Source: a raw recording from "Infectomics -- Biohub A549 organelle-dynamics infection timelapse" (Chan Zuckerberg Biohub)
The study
A collection of timelapses of live A549 human lung adenocarcinoma cells carrying fluorescent organelle reporters, imaged in 3D on the Mantis label-free and light-sheet microscope. With this marker, the archive has uninfected controls (12 fields), dengue virus at MOI 5 (12 fields) and Zika virus at MOI 5 (6 fields).

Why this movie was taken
It is one dengue field, from well B2, in a systematic series; nobody chose it for what it shows. Top panel: green is SEC61B, marking the endoplasmic reticulum. Bottom panel: label-free phase of the same field, one plane. The viral sensor (magenta) listed by the archive shows only background in this well, so nothing reports which cells are infected. 50 frames, 30 min apart, from 4 h to 28.5 h after infection (taking the archive's 'hours post perturbation' as the first frame); 0.170 µm per pixel. Fluorescence is a projection that may not span the whole cell depth, shown at fixed contrast with gamma 0.7; the brightest parts can saturate. Bleaching, drift and focus are not corrected. Other fields of this well may overlap this one.

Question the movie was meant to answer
Do the endoplasmic reticulum signal and the shape of the cells change over this period after dengue virus is added, and if so, how and when?

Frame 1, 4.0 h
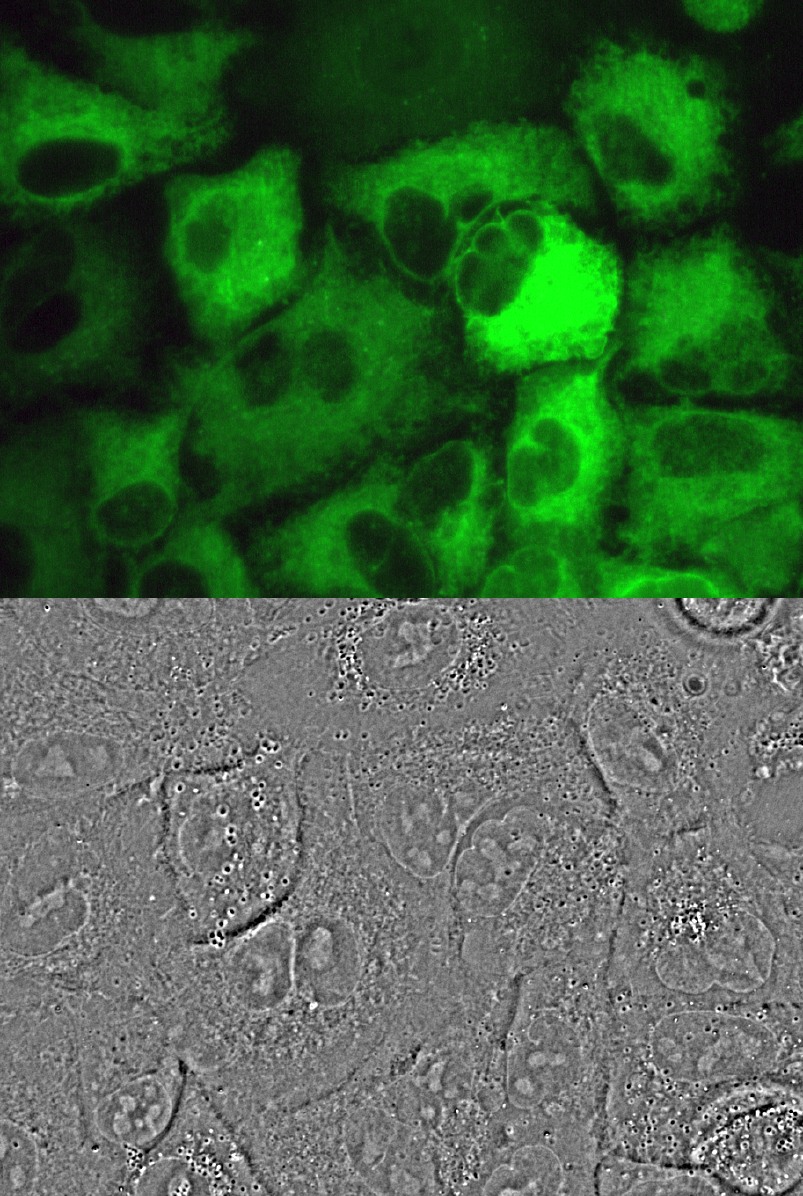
These are A549 lung epithelial cells in a nearly closed sheet, and their endoplasmic reticulum is the organelle that dengue virus will need. SEC61B is a subunit of the translocon, the channel that passes new proteins into or across the ER membrane, so the reporter marks ER sheets, tubules and the nuclear envelope continuous with them. From other work, dengue enters by endocytosis and releases its RNA into the cytoplasm; its polyprotein is made at the ER, where the virus then folds the membrane into replication pockets and buds new particles into the lumen. The movie asks whether that takeover visibly alters the ER or cell shape.

At 4 h, most cells look intact and well spread. Their ER is dense around the nucleus and thins into a lacy periphery, and it rims the nuclei. In phase, nucleoli are distinct and many cells carry small refractile granules, probably lipid droplets or vesicles. One cell with a deeply lobed nucleus has far stronger, saturated SEC61B signal, most likely reflecting reporter expression; lobed and paired nuclei are common in this cancer line. A rounded cell at one edge could be dividing or detaching. Infection is probably at entry or early translation, but nothing here identifies infected cells.

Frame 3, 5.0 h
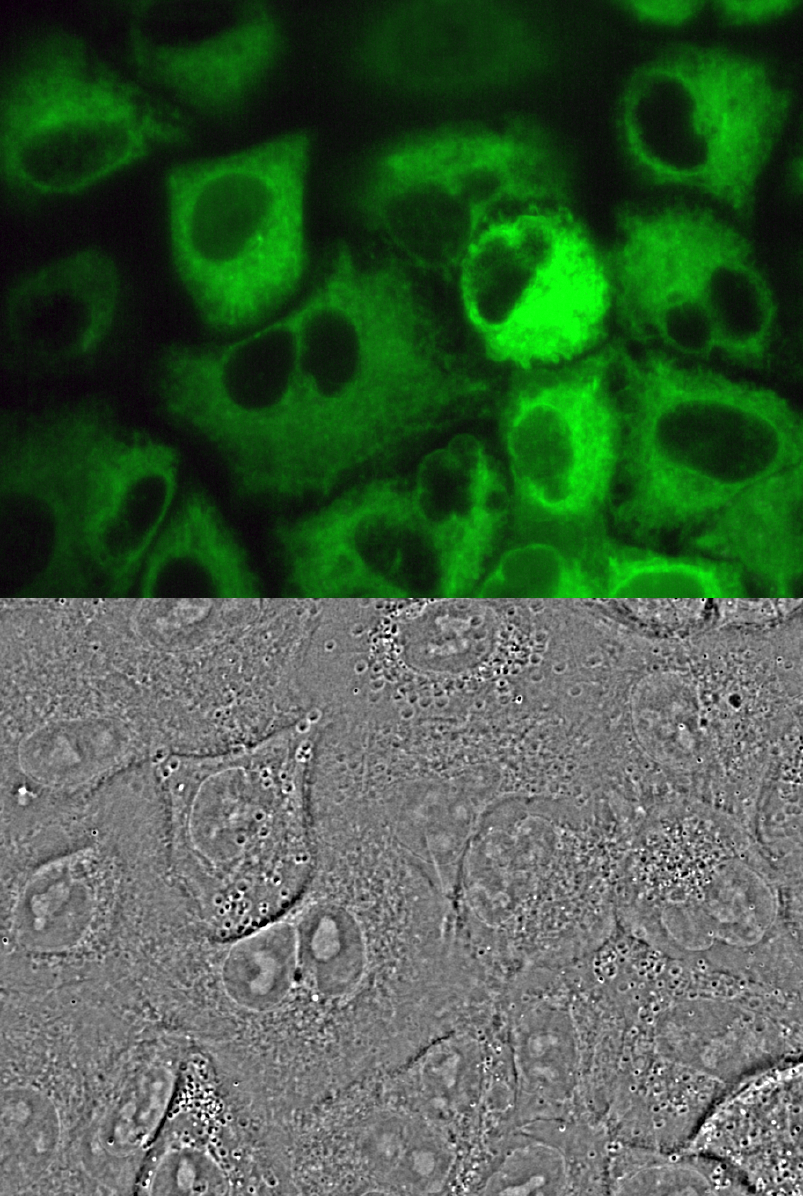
The cells are still behaving like a healthy, mobile monolayer, and dengue has not visibly reorganised the ER. They shift and reshape against their neighbours: the angular cell left of centre draws out a pointed corner, and the granule-rich cell right of the brightest one changes its nuclear profile from lobed to two separate ovals, probably lobes of one nucleus cut at a different depth. Nucleoli remain distinct, and each cell keeps its own reporter level.

Nuclei now look darker and ER margins crisper in nearly every cell at once. A change in sampled depth, excluding ER above or below the nucleus, explains this better than ER remodelling.

The rounded cell at the upper edge is replaced by two adjacent rounded cells from 4.5 h, so the earlier dividing-or-detaching question leans toward division, though a neighbour entering the field could look the same. This early, entry and first translation would probably leave the ER's overall shape unchanged.

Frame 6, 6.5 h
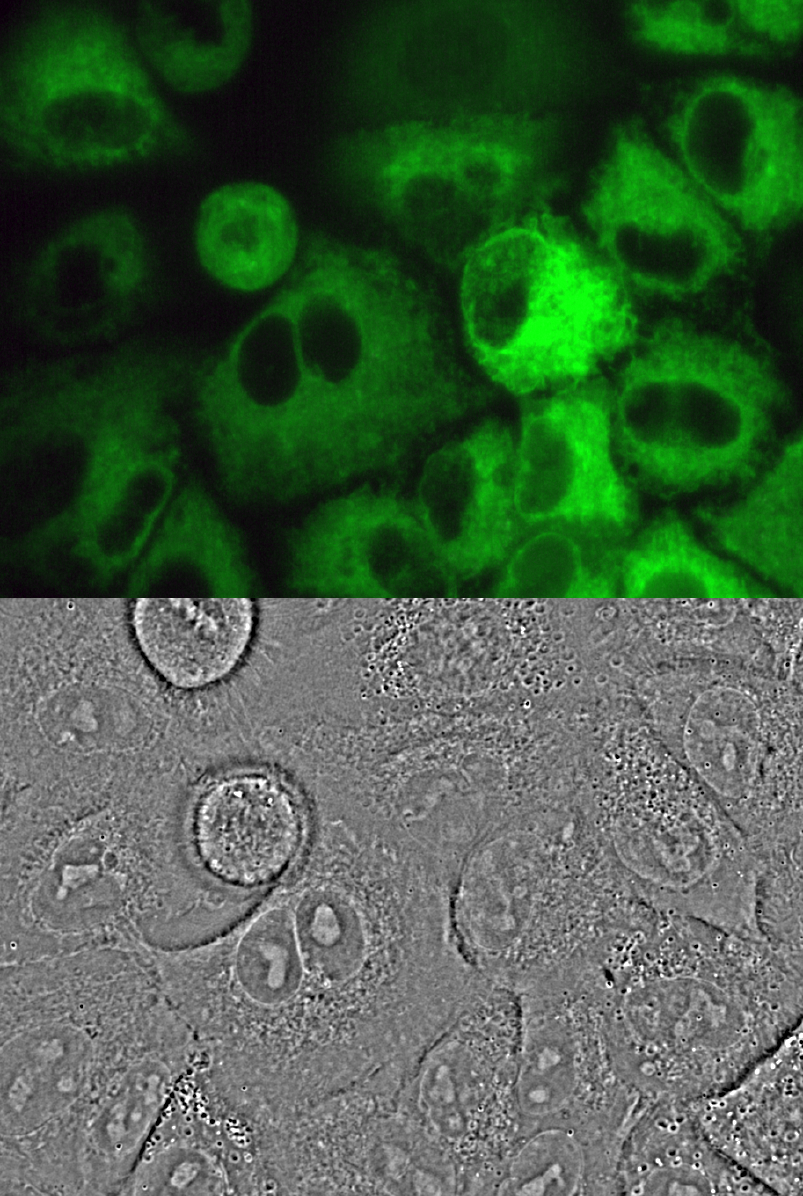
Two cells are rounding up, most likely to enter mitosis. The angular cell left of centre shrinks only slightly by 5.5 h, pulls into a compact polygon by 6 h and is a sphere by 6.5 h. Its nuclear outline and nucleoli disappear in phase, and SEC61B now shows a darker ring around a brighter centre. That would fit a ring of condensed chromosomes excluding ER, seen along the spindle axis after nuclear envelope breakdown. The cell near the upper edge rounds between 6 and 6.5 h, with dense bodies, probably chromosomes, at its middle and fine retraction fibres still anchoring it. Neither shows the blebbing expected of apoptosis, though division must confirm this.

To the right, the two nuclear ovals become one bean-shaped profile at 6 h, supporting a single lobed nucleus. Elsewhere cells keep moving and their ER stays lacy around the nucleus, so no dengue-specific change is apparent; uninfected A549 cells round up for division too.

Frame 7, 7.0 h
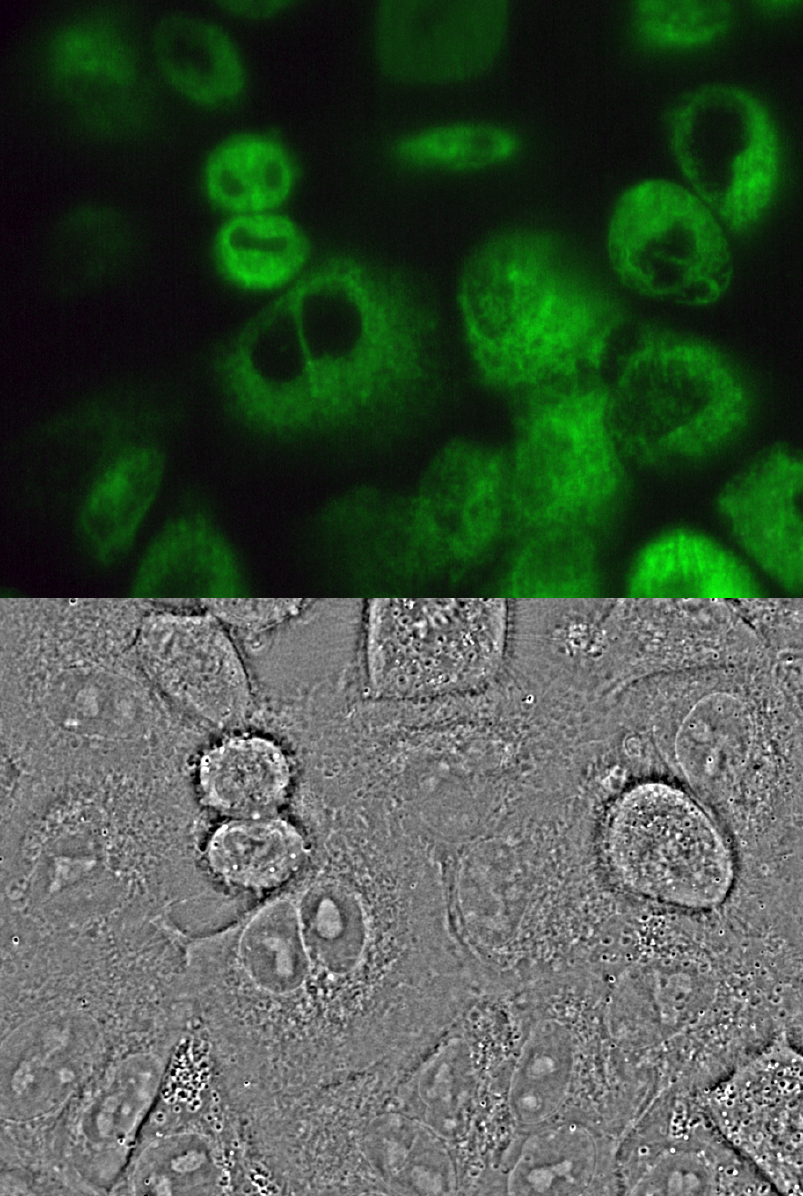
The rounded cell left of centre has divided, confirming that it was in mitosis. Two daughters now press together. In the lower one, SEC61B is excluded from a bar parallel to the division plane, probably still-condensed chromosomes; the upper one's two dark spots could be its chromosome mass cut through a bend or ring. This fits late anaphase or telophase, with ER shared between both daughters. The upper-edge cell is replaced by two adjacent cells and has probably divided too.

The granule-rich cell at right rounds up and loses its nuclear outline in phase, while ER strands cross its nuclear region, suggesting nuclear envelope breakdown. The granular cell at the top also contracts; its fate is unclear.

Flat cells lose SEC61B signal and sharp nuclear rims, yet phase shows them intact with nucleoli. Tall, rounded cells stay sharp, so sampling has probably moved higher; this is not evidence of ER loss or dengue damage.

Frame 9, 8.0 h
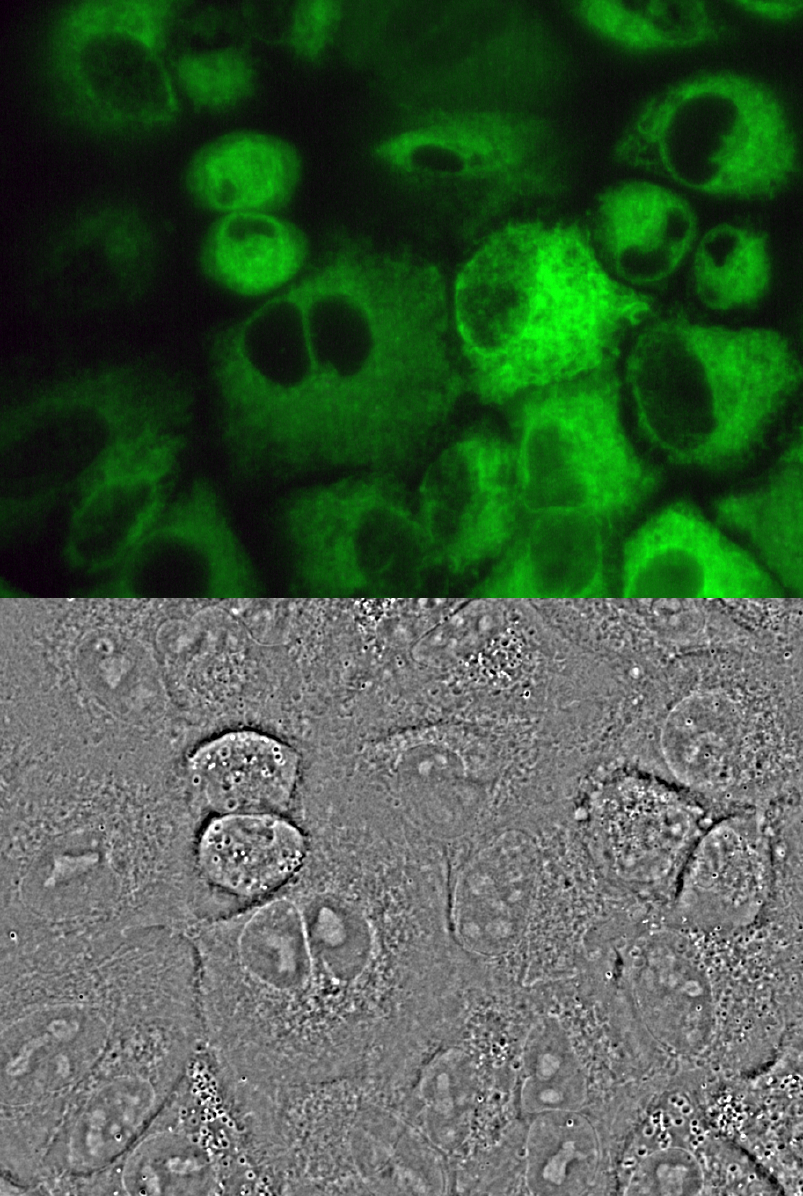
The granule-rich cell at right has divided, confirming that its rounding was mitosis. At 7.5 h its two round daughters each exclude SEC61B from a bar, and the bars lie roughly parallel, as expected of separated chromosome sets in late anaphase or telophase. By 8 h, ER borders smooth dark compartments in both daughters, so nuclei are probably re-forming, since new nuclear envelope is built from ER membrane. The larger daughter's two compartments could be lobes of one nucleus, as in its mother. Both are losing their spherical outline as they begin to spread. The earlier pair, left of centre, stays compact.

The contracted granular cell at the top has flattened again by 7.5 h with no division visible, which argues against death.

Flat cells regain SEC61B signal and nuclear rims, supporting a depth shift rather than ER loss at 7 h. Several cells now have ER densest on the same side of the nucleus; that shared direction suggests sampling geometry, not viral remodelling.

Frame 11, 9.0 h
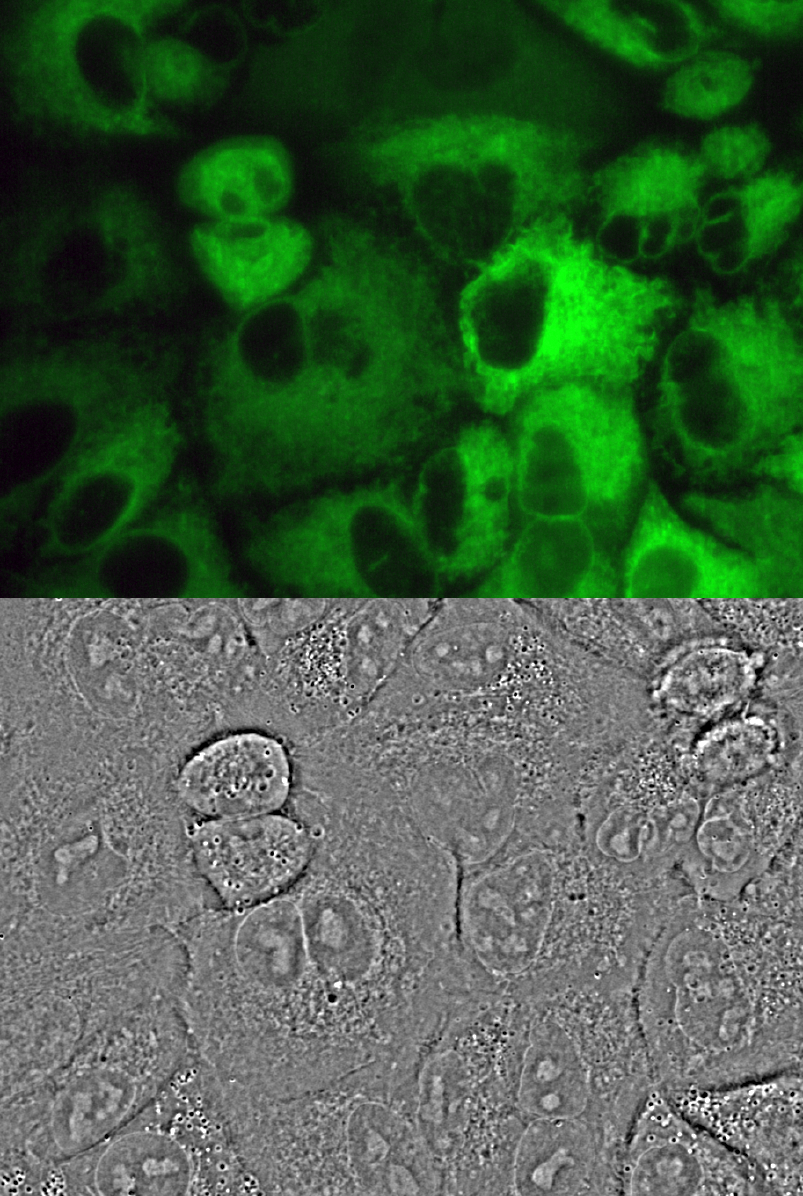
A third cell passes through mitosis within an hour. The large-nucleus cell at upper right is flat, with a clear nuclear outline, at 8 h. By 8.5 h it is a sphere with no nuclear outline in phase, and SEC61B is spread through most of its interior, as expected after nuclear envelope breakdown. By 9 h two smaller, similar bodies replace it, most likely daughters at or just after cytokinesis; their scalloped edges fit the cortical blebbing common at that stage, though spreading must confirm they are viable.

The granule-rich cell's daughters have flattened by 8.5 h. Nucleoli have returned, and ER membrane outlines and partitions several nuclear compartments in each, so these are deeply lobed or possibly separate nuclei formed after uneven segregation. The pair left of centre, by contrast, still holds its rounded shape two hours after division.

Nuclear interiors clear in several flat cells, consistent with changing depth. No dengue-specific ER change is evident; infection has not visibly stopped cycling here.

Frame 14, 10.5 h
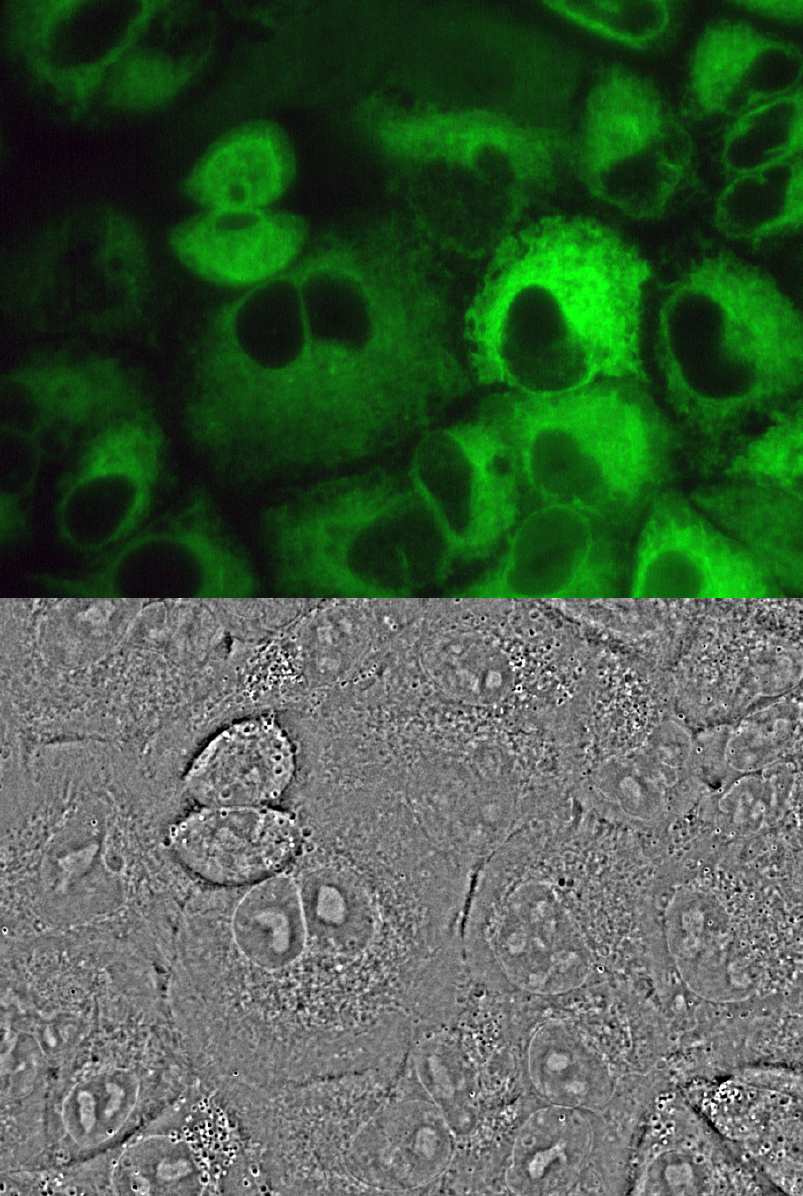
The daughters of the third mitosis, at upper right, are rebuilding interphase architecture quickly, confirming a viable division. By 9.5 h SEC61B rims dark nuclear compartments in both, and by 10 h they have largely flattened into the sheet, so reattachment follows nuclear reassembly within about an hour. The left-of-centre pair remains rounded 3.5 h after dividing, with only tapered ends suggesting slow spreading. Poor access to substrate in the crowded sheet could explain this; nothing ties it to dengue.

In the granule-rich cell's left daughter, the separate compartments now look like one main nucleus crossed by ER strands, favouring a lobed nucleus, although depth can alter that profile.

The brightest cell's nucleus shifts toward its lower neighbour in both SEC61B and phase, and the dense ER comes to lie beside and above it. Its periphery keeps a frayed, tubular network. This looks like cytoskeleton-driven repositioning during migration, with no clear virus-induced ER remodelling.

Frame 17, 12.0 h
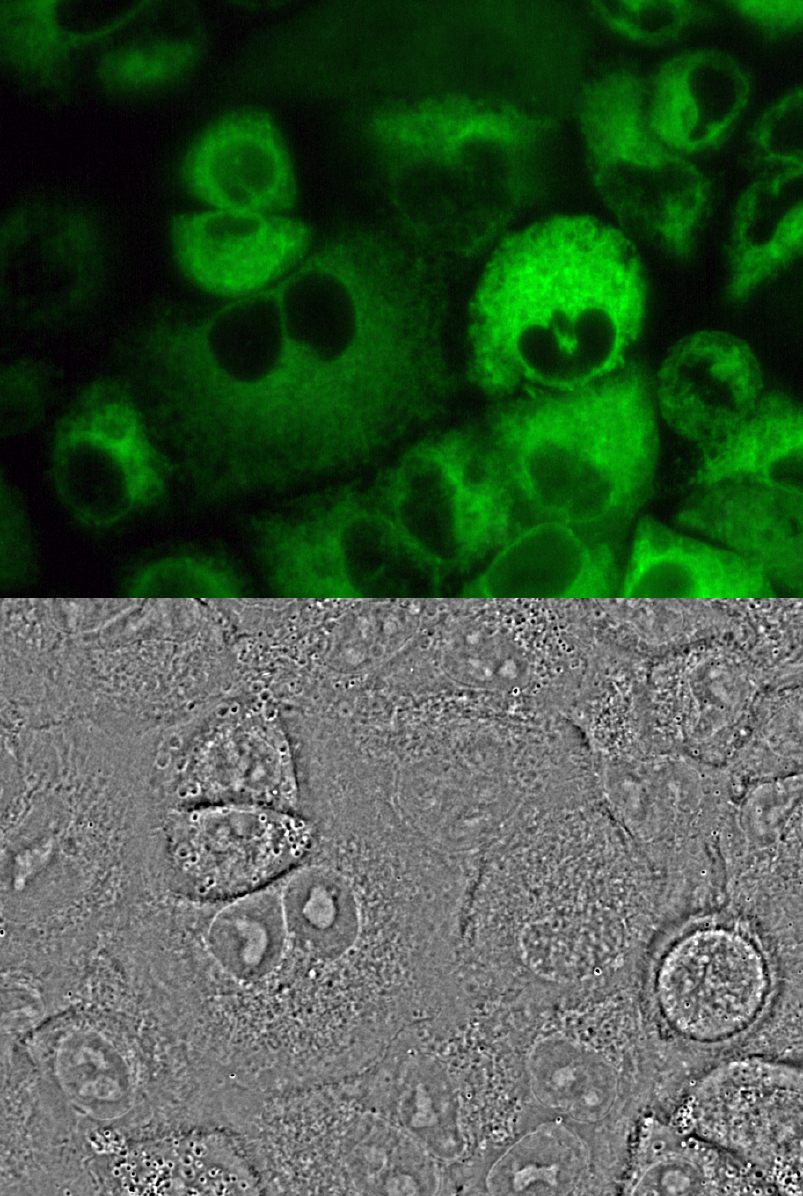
A fourth cell is most likely entering mitosis: the neighbour to the right of the brightest cell stays spread through 11.5 h, when it is angular with a clear oval nucleus, and is a sphere by 12 h. Its nuclear outline is lost in phase, and SEC61B fills the outer cytoplasm around an irregular dark core, consistent with condensed chromosomes excluding ER after envelope breakdown. It shows no obvious blebbing, but division must confirm this reading.

The brightest cell's smooth oval nuclear profile becomes heart-shaped at 12 h, with ER filling the cleft, while its frayed margin becomes smoother and rounder. Its nucleoli also fade in phase. This could be early prophase, when microtubules can indent the envelope, but its nucleus was already lobed and a depth shift may contribute.

The slow pair left of centre is now rebuilding and spreading five hours after division, with a clearer ER-rimmed nucleus in the upper daughter. No dengue-specific ER change is apparent.

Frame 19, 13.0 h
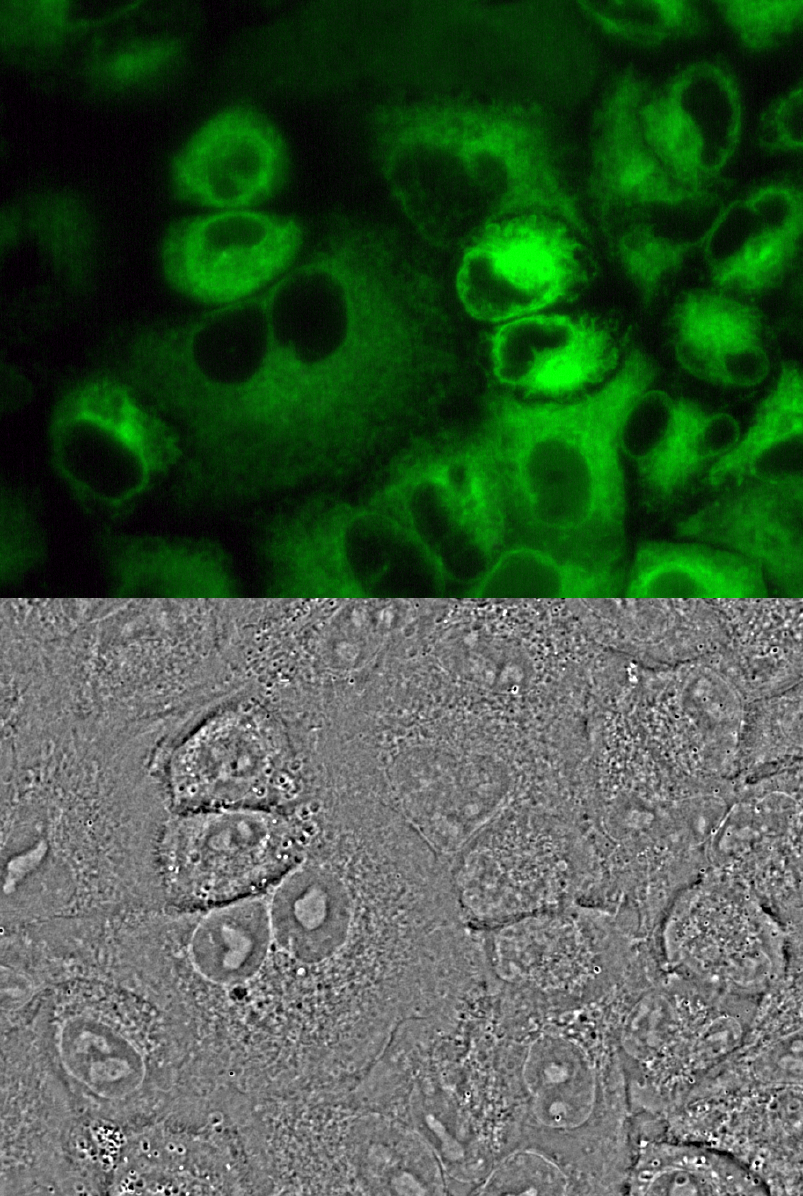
The fourth mitosis is confirmed, and the brightest cell completes a fifth, supporting the prophase reading of its indented nucleus. At 12.5 h this cell is a sphere with no nuclear outline in phase. SEC61B forms a thick ring around a ragged core crossed by a few fine strands, as expected when ER is held away from spindle and chromosomes, probably in prometaphase or metaphase. By 13 h two daughters have ER-rimmed, curved nuclei and are already flat in phase, so segregation and nuclear reassembly took under 30 minutes. Their saturated ER lies against each nucleus's concave face, with frayed strands reaching into the spreading margin. Inherited ER packed into still-compact daughters explains this better than viral remodelling.

The neighbour to its right is two spheres by 12.5 h, both flattening by 13 h. Its lower daughter has two well-separated ER-rimmed compartments, either lobes of one nucleus or the product of uneven segregation. The left-of-centre pair remains compact, though with clear nuclei and nucleoli. No dengue-specific change is evident.

